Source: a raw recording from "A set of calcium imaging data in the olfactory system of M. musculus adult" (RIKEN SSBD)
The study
In vivo two-photon GCaMP imaging of the adult mouse olfactory system, from sensory neurons to mitral/tufted cells, comparing activity during nasal airflow (natural breathing, artificial sniffs or continuous flow) and during odors at several dilutions.

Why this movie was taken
It is one trial of a series pairing valeraldehyde or benzaldehyde (1:100) with periodic or continuous airflow. This one is labelled valeraldehyde, periodic: one artificial sniff per 0.6 s. Another trial has the same caption. Tissue is olfactory bulb, mitral/tufted cells (dendrites in glomeruli, inferred); GCaMP variant not recorded. Both panels show the same 509 x 24 µm strip, 0.66 µm per pixel. Top: gray fluorescence, lightly smoothed. Bottom: dF/F against the 47-52 s mean, 4 µm blur: black no change, red +30%, yellow +80%, white +150% or more, blue -25%, cyan -50%. 207 frames, 0.106 s apart, each the mean of 3 scans (about 6 frames per sniff), from 47.0 to 68.8 s of a 76 s recording. Odor onset, about 54 s, is inferred from other trials in the series; its end is unknown. No motion or bleaching correction; detector offset not subtracted. No glomerulus is labelled.

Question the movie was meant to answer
Does fluorescence along the strip change with the airflow pulses or the odor, and if so where, when and in which direction?

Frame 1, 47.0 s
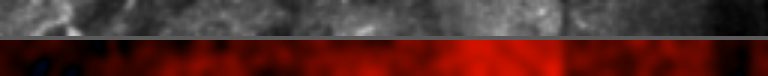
Mitral and tufted cells, the output neurons of the olfactory bulb, most likely carry the GCaMP here, and their apical dendrites branch into tufts inside glomeruli. Each glomerulus gathers axons from sensory neurons expressing one odorant receptor. Glutamate from those axons depolarizes the tufts, calcium enters, and GCaMP brightens, while periglomerular and other inhibitory interneurons curb the response. From other work, sensory neurons also respond to the mechanical force of airflow, so a glomerulus can follow sniffing without odor. This trial drives one artificial sniff every 0.6 s and later adds valeraldehyde, testing whether odor adds to, overrides or suppresses any airflow rhythm.

Before the inferred odor onset, calcium is already above its own 47-52 s mean along most of the strip. It is highest, around +30%, in a bright neuropil patch right of centre, about 80 µm wide and ending abruptly at a thin dark gap, which fits a single glomerulus. Neighbouring neuropil is raised less, and the structures at the left end stay near their mean. This patchiness suggests that inputs differ between glomeruli, probably caught near the crest of an airflow response. A spontaneous burst or slow drift could look the same in one frame; repetition every 0.6 s would support airflow.

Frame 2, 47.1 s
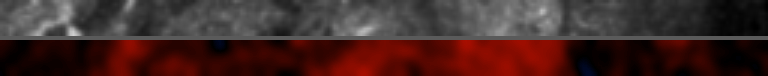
Calcium in the presumed glomerulus right of centre may be starting to fall, as its dF/F drops from about +25-30% to about +17-20%. The neuropil just beyond the dark gap also dims, to near or slightly below its mean, while the neuropil left of the glomerulus holds its level. A falling phase after an airflow response would look like this, as glutamate input wanes, interneurons inhibit the tufts and calcium is pumped out. One 0.1 s step is still too little to separate that from frame-to-frame noise.

The opposite change, a rise to about +15-20% in a thin process toward the left end, probably reports calcium entering a dendrite. The process brightens more than the tissue flanking it, which is why it looks sharper, while the bright left-end structures beside it keep their position and sharpness. A small local focal shift cannot be excluded. The next sniff cycles should help, because a true airflow response should recur in the same structures.

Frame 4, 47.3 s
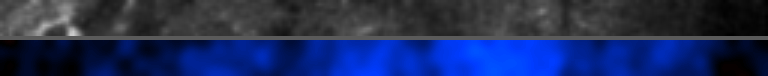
Calcium in the presumed glomerulus right of centre is falling fast, which supports the falling phase suspected earlier. Its dF/F drops from about +20% through just below the mean to about -30%, in two successive steps over 0.2 s. Neuropil to its left falls too, and that beyond the dark gap more modestly, so many tufts seem to be leaving an active phase together, as a shared airflow drive would produce. Glutamate input is probably waning while inhibition and calcium extrusion bring the signal down.

Values below the mean need not indicate active suppression, because the 47-52 s reference averages peaks and troughs of any rhythm. The bright structures at the left end barely change and landmarks stay in place, arguing against a uniform loss of light or large sideways shift, though slight focal movement could still contribute. The thin process near that end lags slightly, then settles near or below its mean, so its earlier rise remains ambiguous. A recovery over the next few frames would support a sniff-locked cycle.

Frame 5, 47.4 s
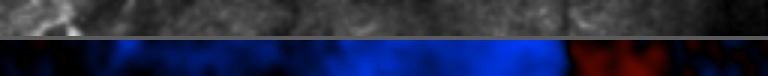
Calcium is rising again in the neuropil beyond the dark gap, from about -15% to roughly +5 to +10% in one 0.1 s step, while the presumed glomerulus on the near side has barely turned, from about -25% to -20%. The difference stops sharply at the gap, and the recovered patch, about 70 µm wide, also brightens in raw fluorescence. Two neighbouring glomeruli with separate sensory inputs would behave this way: tufts in the far one are probably already receiving the next volley of glutamate, while those in the near one are only beginning to recover.

Such a local rise cannot come from a uniform change in light, though a small focal shift could add to it. The shared fall noted earlier therefore need not mean shared timing. In other work, glomeruli lock to different phases of the sniff, and a later rise in the near glomerulus would fit that here.

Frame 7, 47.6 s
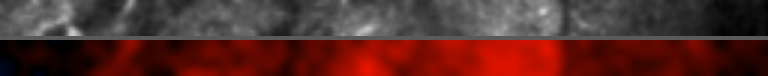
Calcium has climbed back in the presumed glomerulus near the gap, from about -20% to +15%, then about +25 to +30%, as the notes predicted. This is its level at 47.0 s, one 0.6 s sniff period earlier, so a fresh volley of airflow-driven sensory input is the likeliest cause. One repeat cannot yet prove it.

Glomeruli seem to join in sequence. The tufts beyond the gap rose first and have levelled off at about +10%, the near glomerulus follows within about 0.1 s, and a patch of central neuropil reaches only about its mean before jumping to roughly +20%, or +25 to +30% at its brightest. Such lags probably reflect differences in sensory input, tuft excitability or local inhibition.

The thin process toward the left end again brightens late, about one frame after the near glomerulus. Recurrence in the same place while the neighbouring bright structures neither move nor blur favours sniff-linked calcium entry, although a local focal shift repeating with each cycle is not ruled out. The left-end structures still barely respond.

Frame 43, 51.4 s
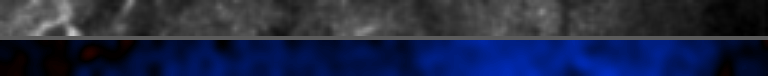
The mitral/tufted tufts are still following the airflow rhythm about six sniffs later, without a clear change in baseline or swing, which supports sniff-locked input over a one-off burst. In the latest 0.6 s cycle the glomerulus near the gap climbs from about -25 or -30% to +25 or +30%, then falls to about -15% now, much as it did near 47 s. Companion trials with continuous airflow lack this rhythm before odor, so the pulses of air, rather than spontaneous bursting, probably pace it. This airflow response precedes the inferred odor onset.

The order also repeats. Averaged over cycles, tufts beyond the gap begin their rise about 0.05-0.07 s before the near glomerulus, and the central patch follows it by about 0.02 s. Such stable offsets probably reflect differences in receptor input or local inhibition. The left-end structures swing by only about 2%. The thin process near them lags the near glomerulus by about 0.06-0.08 s on every cycle, as a calcium response in a dendrite might.

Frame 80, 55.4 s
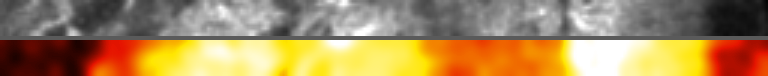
Mitral/tufted tufts are now in a large excitatory response, almost certainly to valeraldehyde. It began at about 54.5 s, within one frame: tufts beyond the gap jumped to about +75% and the central patch to +50%, while the patch left of centre followed 0.1 s later. Calcium stays above its pre-odor mean along most of the strip, even in troughs. Landmarks hold their place and left-end structures rise by under 10%, so movement or brighter light cannot explain it.

The glomerulus near the gap, which swung most before, now holds at about +50 to +60% with almost no rhythm, and the central patch is also steady, at about +110%. The modest percentage does not mean weak drive: airflow had already raised this glomerulus's reference, and in a companion trial with continuous airflow and a lower reference the same odor raises it by over 120%, to a similar raw brightness. Sustained input near a ceiling, or lateral inhibition, may mask its cycle.

Tufts beyond the gap still pulse, reaching +150% or more and dipping to about +65%, so odor input probably arrives in pulses. The patch left of centre also reaches about +150%, then regains only +120%, perhaps early adaptation or growing inhibition.

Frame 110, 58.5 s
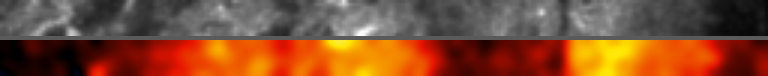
The odor response has partly subsided and tufts across the strip now follow the sniffs again. The glomerulus near the gap has lost its plateau of +50 to +60%: its rhythm re-emerged from about 56.3 s, and it now cycles from about its mean to +25 or +30%. That peak matches its pre-odor level, but its trough is shallower than the earlier -25 or -30%, so some tonic drive or slowly clearing calcium probably remains.

The decline is uneven and mostly in the troughs. Tufts just beyond the gap still reach about +150%, from a trough near +40%, whereas the patch left of centre peaks at only about +70% and drops to about +15 or +20%. The central patch swings from roughly +30 to +85%. Strong pulses persisting beyond the gap argue against the odor simply fading, and stable left-end structures against bleaching; receptor adaptation or interneuron inhibition fits better.

Timing has also shifted. The near glomerulus and central patch now rise nearly with the tufts beyond the gap and roughly 0.1 s earlier in the 0.6 s cycle than before odor, as stronger input could produce, while the left-of-centre patch remains last. Odor pulses with their own timing could do the same.

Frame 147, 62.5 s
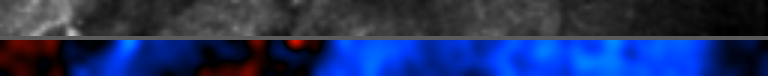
Mitral/tufted tufts have swung from excitation into suppression and for over a second most of them stopped answering the sniffs. The odor pulses continued until about 60.2 s, then calcium fell together across the strip. From 61.0 to 61.8 s the glomerulus near the gap sat flat at -50%, the limit of the scale, far below its pre-odor troughs of -25 or -30%; the central patch sat near -40%, and tufts beyond the gap reached -30 to -35%.

Airflow probably went on, because the left-of-centre patch still pulsed weakly around -10%. The odor has therefore probably ended, after about 6 s; companion trials show the same duration and the same fall. Adapted sensory neurons, lingering inhibition or after-hyperpolarized tufts could then fail to answer air. In earlier work, tuft suppression during odor usually accompanied reduced glutamate input [PMC8059884], which favours a contribution from the sensory axons.

The rhythm is now returning: the near glomerulus managed a small pulse to -35% at 62.0 s and is rising again through about -25%, as is the central patch, while the tufts beyond the gap remain almost flat. The left-end structures stay a few percent above their mean and keep their position, so bleaching or dimming cannot explain this. The thin process has fallen to about -25 or -30%, as it does in companion trials.

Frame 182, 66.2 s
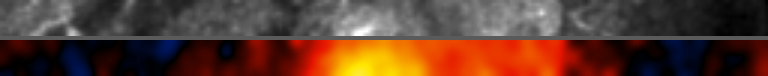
The sniff rhythm has returned strongly, so the suppression at 62.5 s was transient. It rebuilt sniff by sniff: central-patch peaks grew from about +10% at 62.6 s to +40%, +50% and, by 65.0 s, +65 to +70% (about +80% at the brightest), while those of the glomerulus near the gap grew from its mean to about +35 to +45%. Both exceed their pre-odor peaks. Their troughs have returned to about -5% and -25%, the central one higher than before odor. The two rise almost together, and the central patch falls slightly later.

Recovery differs between glomeruli. Tufts beyond the gap, which the odor drove strongly, took longest to resume, but now swing from about -20% to +10%, somewhat more than before odor, around a slightly lower mean. The left-of-centre patch pulses within about ±8%, less than its earlier ±12%. Left-end structures remain near their mean, so a uniform brightening cannot explain this.

Deep troughs with high peaks suggest enhanced responses to each sniff rather than a sustained odor plateau. Released inhibition, rebound excitability or recovery of the sensory neurons may be responsible; residual odor or changed airflow remains possible.

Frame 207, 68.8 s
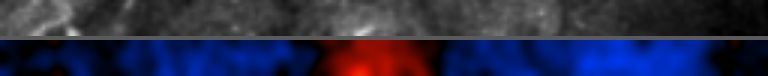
The enhanced sniff response has lasted about four more sniffs with steady peaks, so it is a sustained state rather than a brief rebound. The low calcium now is the falling phase of a cycle, not renewed suppression. Within the latest sniff, central-patch tufts rise from near their pre-odor mean to about +70% (higher at the brightest), then fall to about +20%. The glomerulus near the gap goes from about -20% to about +40%, then to about -10%. Both climb mostly within 0.1-0.2 s, as a synchronous glutamate volley would produce.

Here the two peak in the same frame, and over many cycles the central patch lags by only about 0.04 s; it mainly stays high longer, perhaps through prolonged input or weaker inhibition. Tufts beyond the gap peak at about +10%, as before odor, but from a deeper trough of about -20%, while the left-of-centre patch pulses weakly and has drifted slightly below its mean. The swing has therefore grown most in the central patch, modestly near the gap and beyond it, and shrunk left of centre. This does not simply follow how strongly odor drove each region, so local inhibition, excitability or receptor state probably differ; residual odor remains possible.

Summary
Mitral/tufted tufts probably report sensory input to their glomeruli, shaped by local inhibition. From 47 to about 54.4 s, before the inferred odor onset, calcium followed the 0.6 s sniff. The glomerulus near the gap swung most, from about -25 or -30% to +25 or +30%; tufts beyond the gap led it by about 0.05-0.07 s.

At about 54.5 s, probably when valeraldehyde arrived, most of the strip brightened. Tufts beyond the gap pulsed to +150% or more, while the near glomerulus held at +50 to +60% with little rhythm until about 55.5 s. By 58.5 s troughs had deepened and the near glomerulus cycled again. Tufts beyond the gap kept pulsing strongly until about 60.2 s, so the earlier decline more likely reflects adaptation or inhibition than odor loss. The response lasted 6 s here and in companion periodic trials, so the odor probably ended then.

Calcium then fell below baseline across most of the strip, and from 61.0 to 61.8 s the near glomerulus, central patch and tufts beyond the gap lost their rhythm. Pulses returned from about 62 s near the gap and centrally, and about a second later beyond it. By 65 s the central patch and near glomerulus followed sniffs with larger swings than before odor, continuing to 68.8 s.

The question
Yes for both. Fluorescence follows airflow before odor, most in the near glomerulus (about ±26% at 0.6 s) and hardly at the left end (about 2%); companion trials with continuous airflow show no such rhythm. Odor raises calcium from about 54.5 s, most strongly beyond the gap and left of centre at first, with pulses riding on the rise. After about 60.5 s the direction reverses to suppression (deepest 61-62 s), then rhythm returns unevenly (62-68.8 s).

Pulsing during odor does not by itself show airflow drive, because it also occurs in the continuous-airflow trials, where the odor itself is probably pulsed. Stimulus times were not recorded. Position and sharpness of the left-end structures stay steady, so movement is an unlikely cause; the unsubtracted offset limits amplitude comparisons, and glomerular borders are inferred.

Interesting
1. Most tufts passed from odor excitation to about a second without sniff responses, although weak pulses left of centre suggest airflow continued. The silence recurs in the companion valeraldehyde trial and more weakly with benzaldehyde. Sensory adaptation, after-hyperpolarization or lingering inhibition could do this; suppression of these cells during odor usually accompanied reduced glutamate in other work [PMC8059884]. The change is convincing, the cause unknown. Imaging sensory axons alongside tufts, then blocking GABA receptors, would help separate these.

2. The near glomerulus looked weakly driven by odor only because airflow had already raised its reference: with continuous airflow the same odor lifts it over 120%, to a similar raw brightness. Airflow and odor therefore probably share a ceiling there, and odor occludes the sniff rhythm for about a second. With benzaldehyde it kept pulsing, so the masking depends on the odor. I am fairly sure of the occlusion, unsure whether receptors, synapses or inhibition set it. Varying concentration and airflow strength would test it.

3. After odor, sniff responses exceeded pre-odor levels mainly in the central patch (mean peak about +65 to +70% versus +15 to +25%), less so near and beyond the gap, and were smaller left of centre. Both companion periodic trials repeat this, and continuous-airflow trials show no rhythm then, so the pulses need airflow. Disinhibition, heightened excitability or residual odor could raise the gain. Confidence in the effect is high; sensory-axon imaging and a photoionization detector would test the cause.

